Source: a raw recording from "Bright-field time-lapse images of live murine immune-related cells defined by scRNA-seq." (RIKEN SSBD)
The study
The depositors filmed single live mouse cells, then isolated each with an automated cell picker and assigned its type by single-cell RNA sequencing. One set covers three cell lines (T cell, leukemia, hematopoietic progenitor), the other primary blood CD4+ T, CD8+ T and B cells.

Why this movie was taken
It is one of many recordings in a collection pairing live images with sequencing-defined cell types, and was not chosen for an event. This cell was typed as the leukemia line; the three lines were apparently imaged as a mixture (inferred from the file name). Greyscale bright field, Nikon Ti2-E, 20x objective, one focal plane, no fluorescent marker; brightness is optical contrast and depends on focus. 30 frames, 1 min apart, 0 to 29 min. The field is a 32 x 32 µm crop, enlarged 4x to 400 x 400 pixels (0.08 µm per pixel as shown), with fixed contrast and no frames dropped or averaged. The crop appears re-centred on the cell, so travel cannot be measured and surroundings may shift. Any other cell in view is of unknown type. No treatment or stimulus is recorded; medium, temperature and substrate are unknown.

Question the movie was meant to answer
No specific question is recorded; what do the cell's shape, outline and internal texture look like over 29 min, and do they change?

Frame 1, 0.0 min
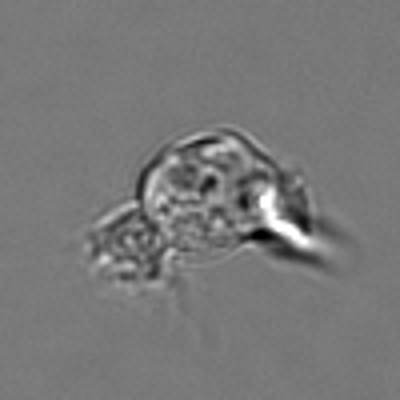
This is a single mouse leukemia cell, typed by sequencing after filming. Its body is about 11-12 µm across, with a granular lobe some 6 µm wide on one flank and a strongly refracting extension on the other. Blood-lineage cells like this generally have a large nucleus in a thin layer of cytoplasm, with a contractile actomyosin cortex under the membrane. Cortical tension keeps such a cell round. Local actin polymerisation or weakening of the cortex lets it push out protrusions or blebs. With no stimulus recorded, the movie probes only how its shape and interior behave unprompted over half an hour.

At the start the cell is not a resting sphere but is drawn out along one axis. The smooth, continuous rim over the dome suggests an intact membrane under tension. The dark compact bodies in a mottled interior could be nucleoli or chromatin clumps in a large nucleus, though vesicles would look similar without a label. The granular lobe may be organelle-rich cytoplasm in a rear or a protrusion, or a separate small cell or fragment pressed against it. The bright extension is probably a thick or tilted process leaving the focal plane. One frame cannot separate a crawling, polarised cell from a blebbing or damaged one; movement of these parts should help.

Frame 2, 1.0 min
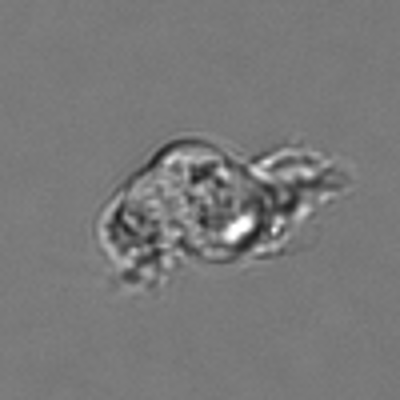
The cell is actively remodelling: within a minute it has reorganised both ends, a speed that fits actin turnover and cortical contraction and argues against a passive, dead cell. The notch between dome and granular lobe has largely smoothed out, and one continuous rim now runs over both. This makes the lobe more likely to be the cell's own cytoplasm than an attached neighbour, though close overlap could look similar.

At the opposite end, the thick refracting process has given way to a folded, veil-like extension about 8 µm long, with several thin edges. These are probably actin-rich ruffles or lamellae lifting through the focal plane. A rolling cell could also bring a different face into view, and the shifted interior texture allows for that. Measured against the stationary background, the outer edge of the granular lobe has advanced about 3 µm toward the ruffling end. That supports a ruffling front followed by a granular rear, as in other migrating leukocytes, although one step does not show how long this polarity lasts.

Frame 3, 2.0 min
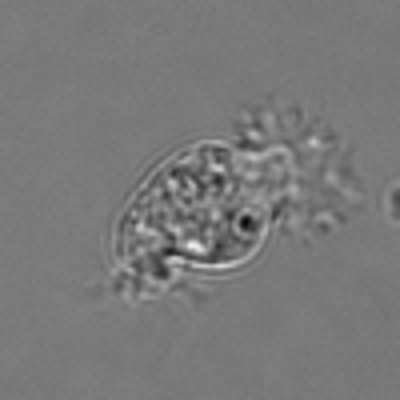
The cell is advancing with its ruffling end in front, and pushes that end out into a broad fan. The folded veil has become a spray of short ridges, roughly 10 µm across and reaching about 6 µm past the body. From the body, a paler, smooth-edged lobe some 4 µm wide bulges into its base. This probably reflects branched actin driving several thin folds outward, with cytoplasm flowing in behind, although a blebbing cortex could produce a similar lobe. Against the stationary background the rear edge has followed by another 3-4 µm, so this is travel as well as reshaping.

The body has drawn into a smoother oval, about 14 by 10 µm, that takes in most of the granular lobe, further support for that lobe being the cell's own cytoplasm. A ragged tuft persists at the opposite end, as expected for a uropod or retraction fibres, so the two-ended polarity has held.

A round body about 1 µm wide now lies inside the membrane near the fan, perhaps a lipid droplet or a macropinosome taken up by ruffling. The rim has switched from dark to bright, so cell height or focus has changed and this body may not be new.

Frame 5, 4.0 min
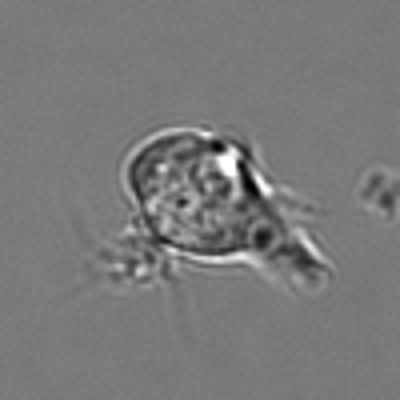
The cell is repeatedly giving up one protrusion and building another, so it has no lasting front. Within a minute the broad fan was gone and the body had flattened into an angular shape, with a pointed process on a different flank. By 4 min that process had gone too, the body had rounded up to about 12 by 10 µm, and a tapered extension some 5 µm long had formed elsewhere. This probably reflects short-lived actin assembly competing with cortical contraction. The strongly refracting ridge is probably a steep membrane fold.

The ragged tuft has stayed within about 1 µm of one place on the stationary background since 2 min, and now trails faint, hair-like strands, as retraction fibres at an adhesive rear would. The advance of the first two minutes has therefore stopped at this end. Its constancy argues against simple rolling, though some tilting remains possible. Only the tufted end is stable; the earlier two-ended polarity did not last.

The round body persists and now sits at the base of the new extension, so it is a durable inclusion, perhaps carried there by cytoplasmic flow.

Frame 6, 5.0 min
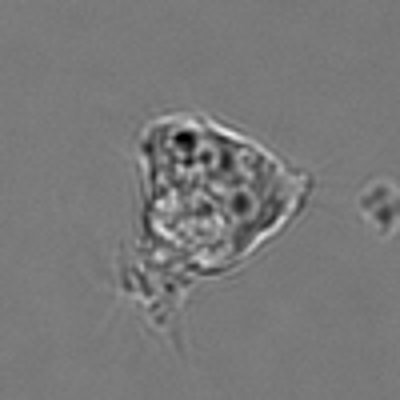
The cell has swapped its tapered extension for a broader, flatter shape, probably by spreading against the substrate. The extension and the steep refracting fold are both gone, and the body is now a rounded triangle about 13-14 by 13 µm. Its sides run nearly straight between corners, as membrane and cortex do when pulled taut between a few anchored points. A smooth, organelle-poor corner opposite the tuft is probably a thin actin-filled lamella. Weaker refraction fits a thinner cell; a fragment lying nearby is as sharp as it was a minute ago, so a focus change is an unlikely cause.

Several dark, haloed bodies about 1-2 µm across now stand out in the cytoplasm. They could be vacuoles, macropinosomes or lipid droplets, and flattening may simply have brought them into focus. One resembles the earlier round inclusion and, if the same, has moved about 3 µm inward as the extension was withdrawn.

The tuft has drawn into a granular, tapering tail with fine strands, further evidence of an adhesive rear under tension.

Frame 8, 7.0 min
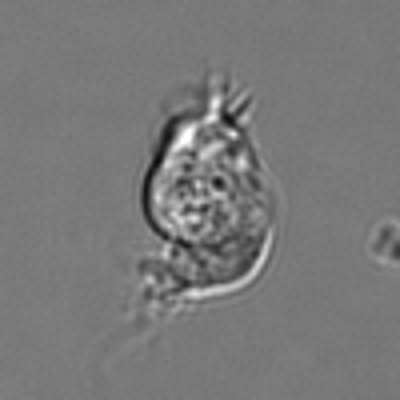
The cell has given up its anchored, flattened shape and surged away from its tail, so the spreading was brief. By 6 min the taut corners had released and most of the outline had rounded into a smooth dome about 12 µm across, as expected when cortical tension draws in a cell that has lost attachments. Folded membrane bulged from its base beside the tail.

A minute later that edge is smooth and the cell is pear-shaped, about 14-15 by 10-11 µm, with narrow spikes some 2-4 µm long at the end opposite the tail. These are probably actin-rich folds seen edge-on or short filopodia, though retraction remnants could look similar. Against the stationary background the body centre has moved about 4 µm in that direction, while the tail shifted by less than 2 µm and keeps a long trailing strand. Stretching away from a nearly fixed point argues against simple rolling and fits a lasting adhesive rear.

Two dark inclusions were sharp at 6 min but only one is clear now. The other probably left the focal plane as the cell thickened, so its loss need not mean secretion or digestion.

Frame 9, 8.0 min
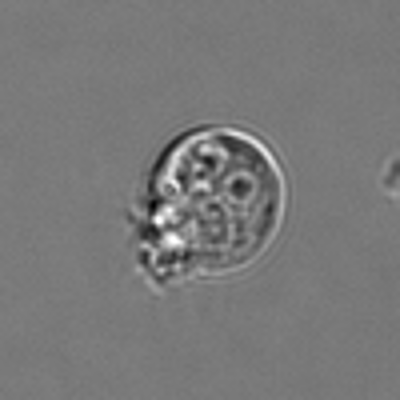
The cell has pulled in its leading spikes, rounded up and recoiled toward its tail, as expected when cortical actomyosin contracts faster than actin can push outward. In one minute the pear has become a nearly smooth body about 11 by 12 µm. Measured against the stationary background, the leading side fell back about 8 µm and the body centre 5-6 µm, which undoes the last surge. Tilting of the long axis could account for some of the shortening, but not for this return.

The tail stays on the same flank, so the asymmetry outlasts rounding, but it is now a compact, strongly refracting cluster of folds and short projections. Excess membrane and cortex have probably gathered there. The long trailing strand is no longer visible; it may have retracted, detached or left focus. Recoil toward the tail is what a tethered rear would produce, so adhesion there remains plausible.

Granules are concentrated toward the tail side, while the cytoplasm under the opposite membrane is clearer. The haloed inclusion persists but looks larger, its dark core about 1.5 µm wide. Swelling or fusion of a vacuole is possible, though a change in its depth would enlarge it too.

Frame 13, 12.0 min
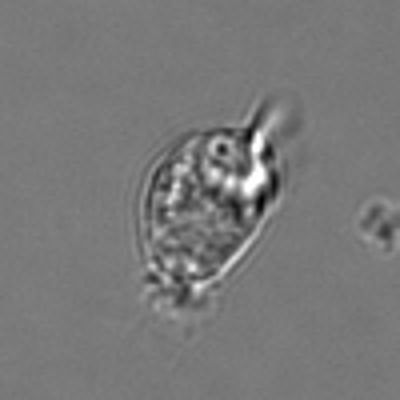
The cell has cycled through spreading and back to a two-ended shape, with its new protrusion opposite the tail. From the rounded state it became oval, then by 10 min a rounded triangle with hair-like strands at several corners, probably retraction fibres or filopodia holding a taut cortex. At 11 min a thin fold stood at an angular edge. By 12 min that region carried steep, strongly refracting folds and a process some 3-4 µm long, while the body had lengthened to about 14 by 10 µm. Local actin assembly probably drives the folds as cortical tension narrows the body, although tilting could exaggerate both.

The body centre barely moved at 8-10 min, then shifted about 3 µm away from the tail in the last minute, a second surge in the same direction as at 7 min. The tail stayed on the same side; a dark process about 4 µm long stood beside it at 9 min and fine strands reappeared there at 9-10 min, adding to the case for adhesion.

A haloed inclusion, probably the same one, now lies near the new process. Its core is smaller, about 1 µm, so the earlier enlargement was more likely a change in depth than swelling.

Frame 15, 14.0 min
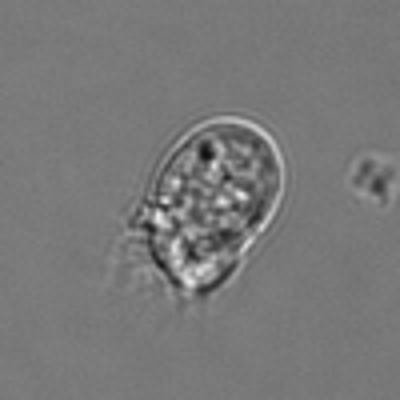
The cell has withdrawn its protrusion at the end opposite the tail and recoiled toward the tail for a second time. Within a minute the process and steep folds gave way to a smooth dome, while several hair-like strands, up to about 6 µm long, fanned out around the tail. By 14 min they were shorter and fainter, and the tail had filled into a smooth-edged granular lobe continuous with the body, now about 14-15 by 10 µm. Contraction at the front probably pushed cytoplasm tailward, although a change of tilt could bring the same parts into view.

The strands may be retraction fibres or newly extended filopodia. Relative to a nearby fragment, the cell lies about 3-4 µm further toward its tail side. The fragment has kept its place against the stationary background to within about 1 µm, so it is the cell that moved. Surge and recoil about one end fit a tethered rear, but here the lobe overran the tuft, so the hold on the substrate must be loose or replaceable.

The dark inclusion stays near the dome; its changing halo probably reflects its depth, since the fragment stays equally sharp.

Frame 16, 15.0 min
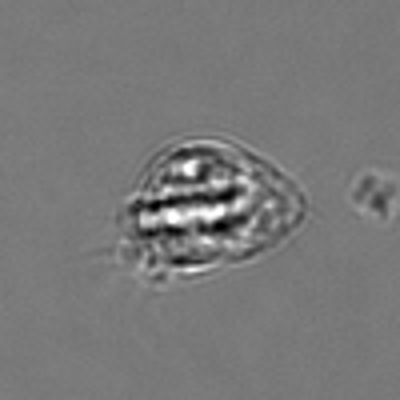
The cell has redistributed its cytoplasm, giving up the granular lobe near the tail and spreading a tapered corner from a neighbouring flank. Measured against the nearby fragment, the dome barely moved, the lobe withdrew about 3 µm and the new corner advanced by 1.5-2 µm, so this is reshaping more than drift. The corner's pale, finely granular margin and double outline fit a thin, probably actin-driven lamella.

Across the thicker part, strongly contrasted bands about 9 µm long run toward the corner. They are probably a steep fold or furrow in the upper membrane, gathered as the cell contracts and spreads in different places, though a creased nucleus or a tilted cell could look similar. The fragment looks nearly unchanged, so a focus shift alone is unlikely.

The tail keeps its flank but is now a compact tuft with a faint strand, so most of the fan of strands has retracted or left focus. The dark inclusion is no longer identifiable; a bright spot near its position may be the same body at another depth.

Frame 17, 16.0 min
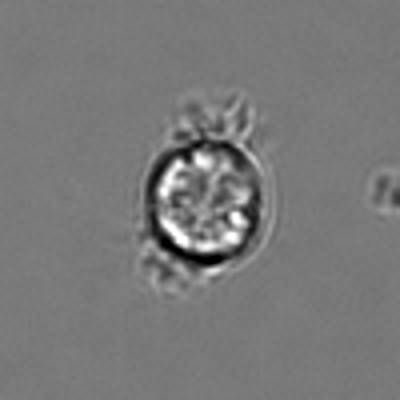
The cell has pulled in its lamella and rounded up, while a fresh cluster of ruffles has formed on the dome opposite the tail. Measured against the fragment, the corner's edge withdrew about 4 µm, whereas the tail side barely moved. Contraction was therefore one-sided, as expected if that lamella lost its actin support or adhesion. The body is now about 9-10 by 10 µm with a strongly refracting rim, which fits a thicker, steep-sided cell. A pale crescent about 1 µm wide on the former corner side may be the last of the lamella.

The new ruffles span about 6-7 µm and rise some 3-4 µm, probably from local actin assembly, though membrane gathered by rounding could contribute. The tail tuft persists, so the two-ended layout has returned.

The long bands have vanished, which favours a transient membrane fold over a creased nucleus. Mottled patches fill the interior, perhaps chromatin clumps, while bright granules lie near the rim; none can be confidently matched to the earlier inclusion.

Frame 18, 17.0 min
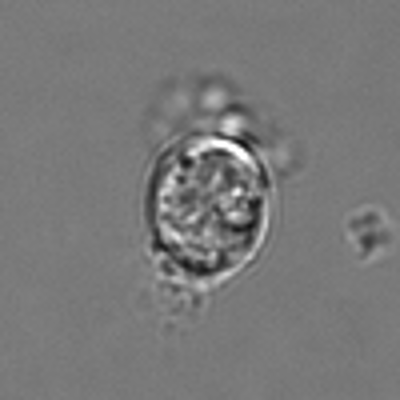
The cell has re-lengthened, probably by pushing its dome forward from a tail that lagged behind. The body has gone from nearly round to an oval about 12-13 by 10 µm. Measured against the fragment, the dome advanced roughly 3-4 µm, the tail-side edge only about 2 µm, and the tail now straggles some 3 µm behind. This fits cytoplasm flowing forward while a tethered rear resists, and is the third surge away from the tail. The fragment has turned, but its centre holds its place to within about 1 µm, so the advance is the cell's own.

The ruffles have given way to blurred, rounded knobs about 1-2 µm wide around the dome. Since the body and fragment remain sharp, these projections have probably tilted out of focus; small blebs are an alternative. A refracting arc under the dome is probably a steep membrane edge.

The former crescent side has filled with granular cytoplasm, while the thick dark rim has weakened, as expected if the cell flattened again; the fragment's unchanged sharpness argues against a focus change.

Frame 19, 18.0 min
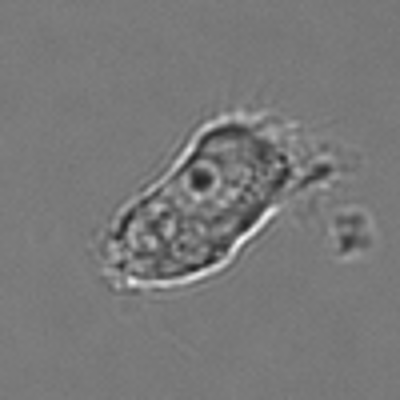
The cell has switched from a compact oval to an elongated, two-ended shape along a new axis, turned roughly 40° from that of a minute ago, probably by squeezing its flanks while two ends extended. It went from about 12-13 by 10 µm to roughly 17 by 8 µm. The narrower body could hold a similar volume, so reshaping is more likely than swelling, although some of the gain could be a tilted cell lying flatter. Measured against the fragment, each end moved outward by about 3 µm along the new axis and the body centre shifted by less than 2 µm, so this is stretching and turning more than forward travel. Both long sides are slightly concave, as expected for cortex pulled taut between two ends.

The dome end now bears fine hairs and a separate-looking dark process about 3 µm long, probably filopodia or ruffle remnants. Their sharpness suggests that the earlier knobs were out-of-focus projections, not blebs. The tail keeps a small tuft at the opposite end, swung round by some 4-5 µm.

A haloed inclusion with a core nearly 2 µm wide is sharp again, beside one flank. It is probably the earlier body returned to focus; a newly formed vacuole cannot be excluded.

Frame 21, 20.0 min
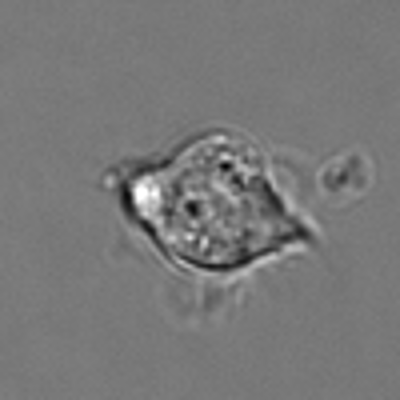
The cell has abandoned its rod shape and built a new, crosswise axis, mostly within the last minute. At 19 min it was still about 18-19 by 8-9 µm, with a smoother dome and most of its hairs and dark process gone. By 20 min it is a diamond about 15 by 11 µm. Measured against the fragment and the stationary background, the dome edge withdrew roughly 6 µm, the tail end hardly moved, and one long flank bulged out by about 6 µm, so the body centre shifted 5-6 µm. Contraction of the old dome, with cytoplasm pushed sideways into new corners, probably did this, though rolling is possible.

Concave edges beside the two sharp corners suggest cortex pulled between anchor points. The brilliant spot in one corner is probably a thick, steep fold; that corner lies within about 2 µm of where the tail end was, so it may be the tail's remnant, although no tuft identifies it. Blurred strands fan out between the corners. The fragment, turned but little displaced, now lies only a micrometre or two from the cell's edge.

At 19 min a curved boundary, possibly the nuclear envelope, seemed to enclose the dark inclusion, so this body could be a nucleolus rather than a vacuole. Two dark bodies are now candidates for it.

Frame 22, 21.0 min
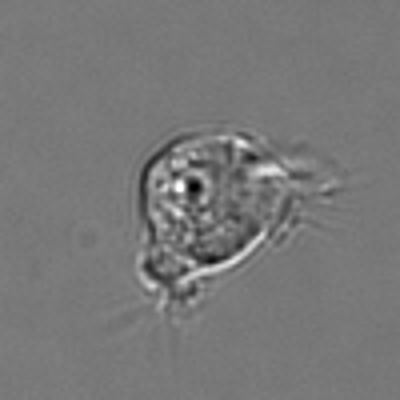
The cell has dismantled its diamond, gathered into a rounded body with two tethered poles, and reached the nearby fragment with one of them. The body is now about 11-12 by 11 µm, and a smooth arc has replaced the strongly refracting corner, as expected if that steep fold was absorbed when cortical tension pulled the corner in. One new pole is a granular knob some 3-4 µm wide, formed where the blurred strands lay a minute ago; the other is a folded tuft. Both carry fine, nearly straight strands up to about 5 µm long, probably retraction fibres, although filopodia look similar. The margin between them is smooth and nearly straight, which fits cortex held taut between attachments.

Against the stationary background the body centre has moved 2-3 µm toward the fragment. The folded tuft and its strands now lie across the place where the fragment rested, and no separate fragment can be seen. The cell may be probing, covering or pulling it. With the bright corner withdrawn, neither pole can be matched securely to the old tail.

A haloed inclusion about 1.5 µm wide is sharp among granules beside a smoother region that may be the nucleus. If it is the same body, this favours a vacuole or lipid droplet over my nucleolus suggestion, though overlap in depth could mislead.

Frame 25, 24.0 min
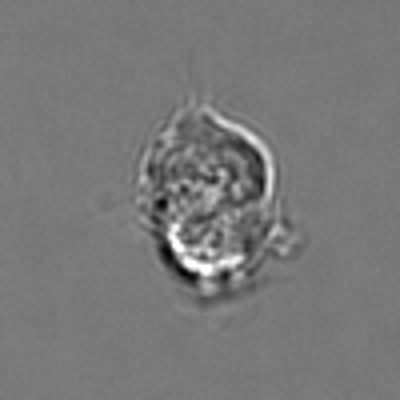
The cell has covered and then displaced the nearby fragment while emptying one pole, swelling the other and folding both into a new axis. At 22 min a folded tuft about 3-4 µm wide, with dark granules, sat where the fragment had rested. By 23 min a smooth dome bordered that place, with only a faint smudge outside it, and by 24 min the cell had drawn back and left it bare. The fragment was probably carried on the surface, pushed aside or taken up; the frames do not show which.

Meanwhile the granular knob pinched outward and ruffled, then broadened into a lobe some 5-6 µm wide. Cortical contraction probably pushed cytoplasm into it. Within another minute the waist between lobe and body was gone, so it was a passing constriction, not division. The body is now about 14 by 10-11 µm, with a thin peaked corner trailing fine strands; a steep, strongly refracting fold has formed at the other end. Tilting could contribute. A stubby projection arose on the smooth margin at 22 min; one probably corresponding to it persists, now a small granular clump.

The large haloed inclusion gave way to several smaller dark bodies, and one about 1 µm wide now lies near a flank. It may have been a vesicle cluster blurred together, though depth changes or fission are possible.

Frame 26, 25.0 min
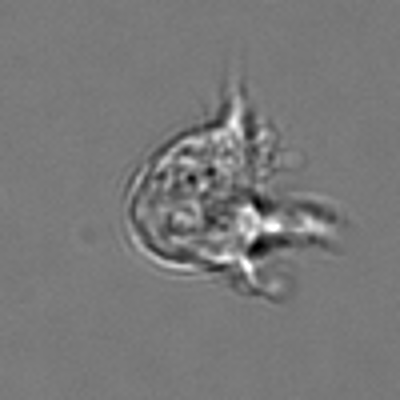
The cell has gathered its protrusive activity onto one flank and rounded the rest into a smooth dome, probably as actin assembly and cortical contraction became segregated to different sides. In one minute the steep fold at one end has gone. A thick, strongly refracting process about 6-7 µm long and 3 µm wide now projects from the active flank, flanked by a tapering spike and a short, hooked process. Between the spike and thick process lie a beaded, ruffle-like margin and a faint round bulge under 2 µm wide, perhaps a small bleb. Measured against the stationary background, the processes reach about 5-6 µm beyond the former edge and the dome follows by 1-2 µm. The dome is therefore the trailing side for now, and the processes are better read as competing pseudopods than as a complex uropod. Rolling could also have brought them into profile.

The spike may be the previous peaked corner pulled taut, and the stubby projection may have become one of the other processes, but neither match is secure.

Two compact dark bodies, each under 1 µm, are now distinct in the cytoplasm. This is compatible with the suggested vesicle cluster, though depth changes could separate or reveal them too.

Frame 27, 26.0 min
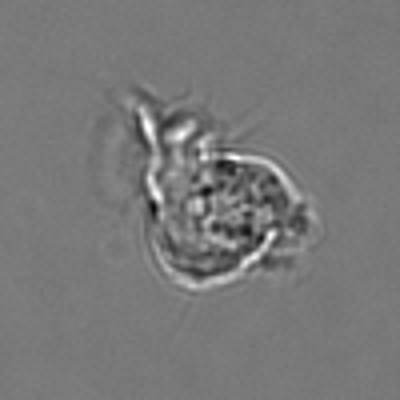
The cell has broken up its one-sided arrangement and again carries protrusions at two ends, so the segregation at 25 min lasted no more than about a minute. The thick process is gone, probably withdrawn by cortical contraction or swung out of profile. A ruffled extension now rises some 5-6 µm from one end, with a sinuous, strongly refracting edge and shorter folds beside it, as expected for local actin assembly lifting membrane. A ragged tuft 3-4 µm across sits at the far end of the body, which is about 12 by 11 µm. Fine strands elsewhere could be retraction fibres or filopodia.

Paler, smoother cytoplasm leads into the ruffles, while dark granules crowd toward the tuft. This resembles a leukocyte's organelle-poor front and granular rear. Measured against the stationary background, the ruffled end advanced about 6 µm and the far side followed by 2-3 µm, reversing the previous minute's advance. The direction of protrusion has therefore switched, and the former dome side carries the new front, if only briefly. Rolling could have produced part of this.

The rim has turned bright, so cell height or focus has changed, and the more numerous dark bodies need not be new.

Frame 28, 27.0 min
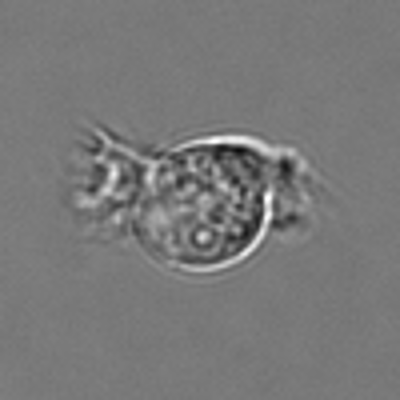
The cell has kept its two-ended layout for a further minute and straightened it, with a rounder body, about 11 by 11 µm, between the ends. The tall ruffled extension has given way to a fan of short, branching ridges, reaching some 5 µm out and now lying almost opposite the tuft. The fan shifted around the body more than the tuft did, so in-plane turning alone cannot explain this. Ruffle turnover is probable: old folds collapse as actin assembles nearby, though rolling could contribute.

The tuft has widened along the membrane to about 7 µm and trails fine strands. Dark granules remain concentrated on its side, while paler cytoplasm lies toward part of the fan. Measured against the stationary background, both body and tuft have moved about 2-3 µm toward the fan's side. Together these support a leukocyte-like front and rear for these two minutes.

A round inclusion now shows a bright core within concentric rings. It is probably a lipid droplet or vacuole, and may be the earlier dark-cored body, since defocus can invert contrast.

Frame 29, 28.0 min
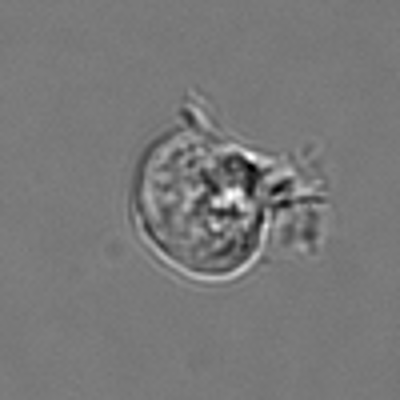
The cell has dismantled its ruffling fan and rounded that end into a smooth dome, while the tuft keeps its flank. Actin assembly probably stopped in the fan and cortical tension drew its membrane in. The body is now about 12 by 11 µm. A single narrow process some 3 µm long stands on a neighbouring flank. It may be the fan's last ridge displaced around the body, or a new fold; because the tuft moved little, in-plane turning alone cannot explain it, though rolling could contribute.

The margin between process and tuft is slightly concave, as expected for cortex pulled taut between two projections. The tuft now bears straight, strongly refracting spikes, probably retraction fibres or filopodia. The fan's rapid loss weakens my case for it as a lasting leukocyte-like front.

A bright, dark-edged patch about 2-3 µm across lies toward the tuft, perhaps clustered vesicles or an overlying membrane fold. The ringed inclusion is no longer identifiable, probably through movement or a change in depth.

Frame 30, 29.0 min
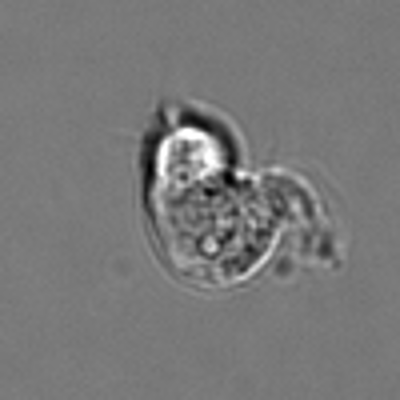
The cell has ended the movie by building two lobes from a nearly round body, probably by cortical contraction driving cytoplasm into weaker or actin-supported regions. Near the narrow process seen at 28 min, a thick, strongly refracting lobe about 5-6 µm wide now rises, with a short spike at its tip that may be that process carried outward. Granules inside the lobe favour a cytoplasm-filled pseudopod over a fresh, organelle-poor bleb, though a mature bleb or part of the cell rolled upward could look similar.

The tuft has broadened into a curved, smooth-edged extension about 7 µm long, with granular cytoplasm at its base and a small dark-granuled clump at its tip, conceivably the displaced fragment. Its earlier spikes may therefore have been folds seen edge-on rather than retraction fibres or filopodia.

A bright-cored inclusion, dark-ringed and about 2 µm across, is sharp again, probably the one seen at 27 min. The bright patch has gone, which favours a passing fold or focus effect. Over 29 min the cell kept reshaping without visible division or collapse and showed no lasting front; against the stationary background it ended only about 8 µm from where it began.

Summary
This single mouse leukemia cell reshaped itself throughout and wandered without going far; it neither divided nor collapsed. In blood-lineage cells generally, actin assembly pushes out folds and processes while cortical actomyosin pulls the cell back toward a sphere. The rapid alternation here fits that balance, although neither actin nor myosin was labelled.

The cell began drawn out, advanced behind a fan of ruffles (0-2 min), flattened into a triangle (5 min), became a spiked pear (7 min) and rounded up (8 min). It elongated by 12 min and rounded again to about 10 µm (16 min). It then stretched to about 17-19 by 8-9 µm (18-19 min) before switching to a diamond (20 min). At 21-22 min it reached a nearby fragment, which was gone from its place by 24 min. Poles, lobes and ruffles formed and withdrew until the cell ended two-lobed (29 min).

A tail tuft kept its flank until about 19 min, but its identity was then lost. Protrusions opposite it rarely lasted more than a minute or two, so the cell established no lasting front.

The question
Shape and outline clearly change: the cell is pear-shaped at 7 min, nearly round with ruffles and a tuft at 16 min, peaked at 24 min and two-lobed at 29 min. The margin alternates between smooth domes, straight or concave edges, folds and fine strands.

Although the crop is re-centred, the faint stationary background and the fragment, which agree to within about 1.5 µm until 20 min, allow travel to be estimated. The body centre moved typically 2 µm per minute and at most about 5-6 µm, but ended only about 8 µm from its start.

Internal texture stays granular and mottled, with dark or bright-cored inclusions appearing and disappearing. Whether it truly changes is unclear. The fragment stayed equally sharp from 4 to 20 min, so microscope focus was steady then, but cell thickness, depth and tilt alter the same contrast, and the nucleus is never securely outlined. One plane each minute cannot fully separate reshaping from rolling, and one cell cannot show what typifies the leukemia line.

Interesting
1. The cell repeatedly surges away from its tail and recoils (out at 7, 12 and 17-19 min; back at 8, 13 and 20 min), while the tail stays within about 3 µm of one place on the dish from 2 to 19 min. This could mean a uropod-like adhesive rear tethering a cell whose front is unstable, or simply a store of folded membrane on one side. In T cells, loss of a stable uropod and lamellipodium brings frequent turning (PMC2808253). I am confident of the movements, not of the cause or of a regular period. Faster 3D imaging with actin and myosin reporters, CD44 or phospho-ERM, and myosin or Arp2/3 inhibitors would test it.

2. The cell covers the fragment at 21-22 min, and its resting place is bare at 24 min. The cell may have carried it, pushed it aside or engulfed it. I am fairly sure of contact and displacement, unsure of the fate. A labelled particle and z-stacks would show whether it was internalised.

3. A haloed inclusion about 1-2 µm wide recurs, dark-cored at 7 min and bright-cored at 29 min. It may be a lipid droplet, vacuole or macropinosome, or several different bodies. My confidence in a single identity is low. Z-stacks with a neutral-lipid dye, a lysosome dye and fluorescent dextran could distinguish these.

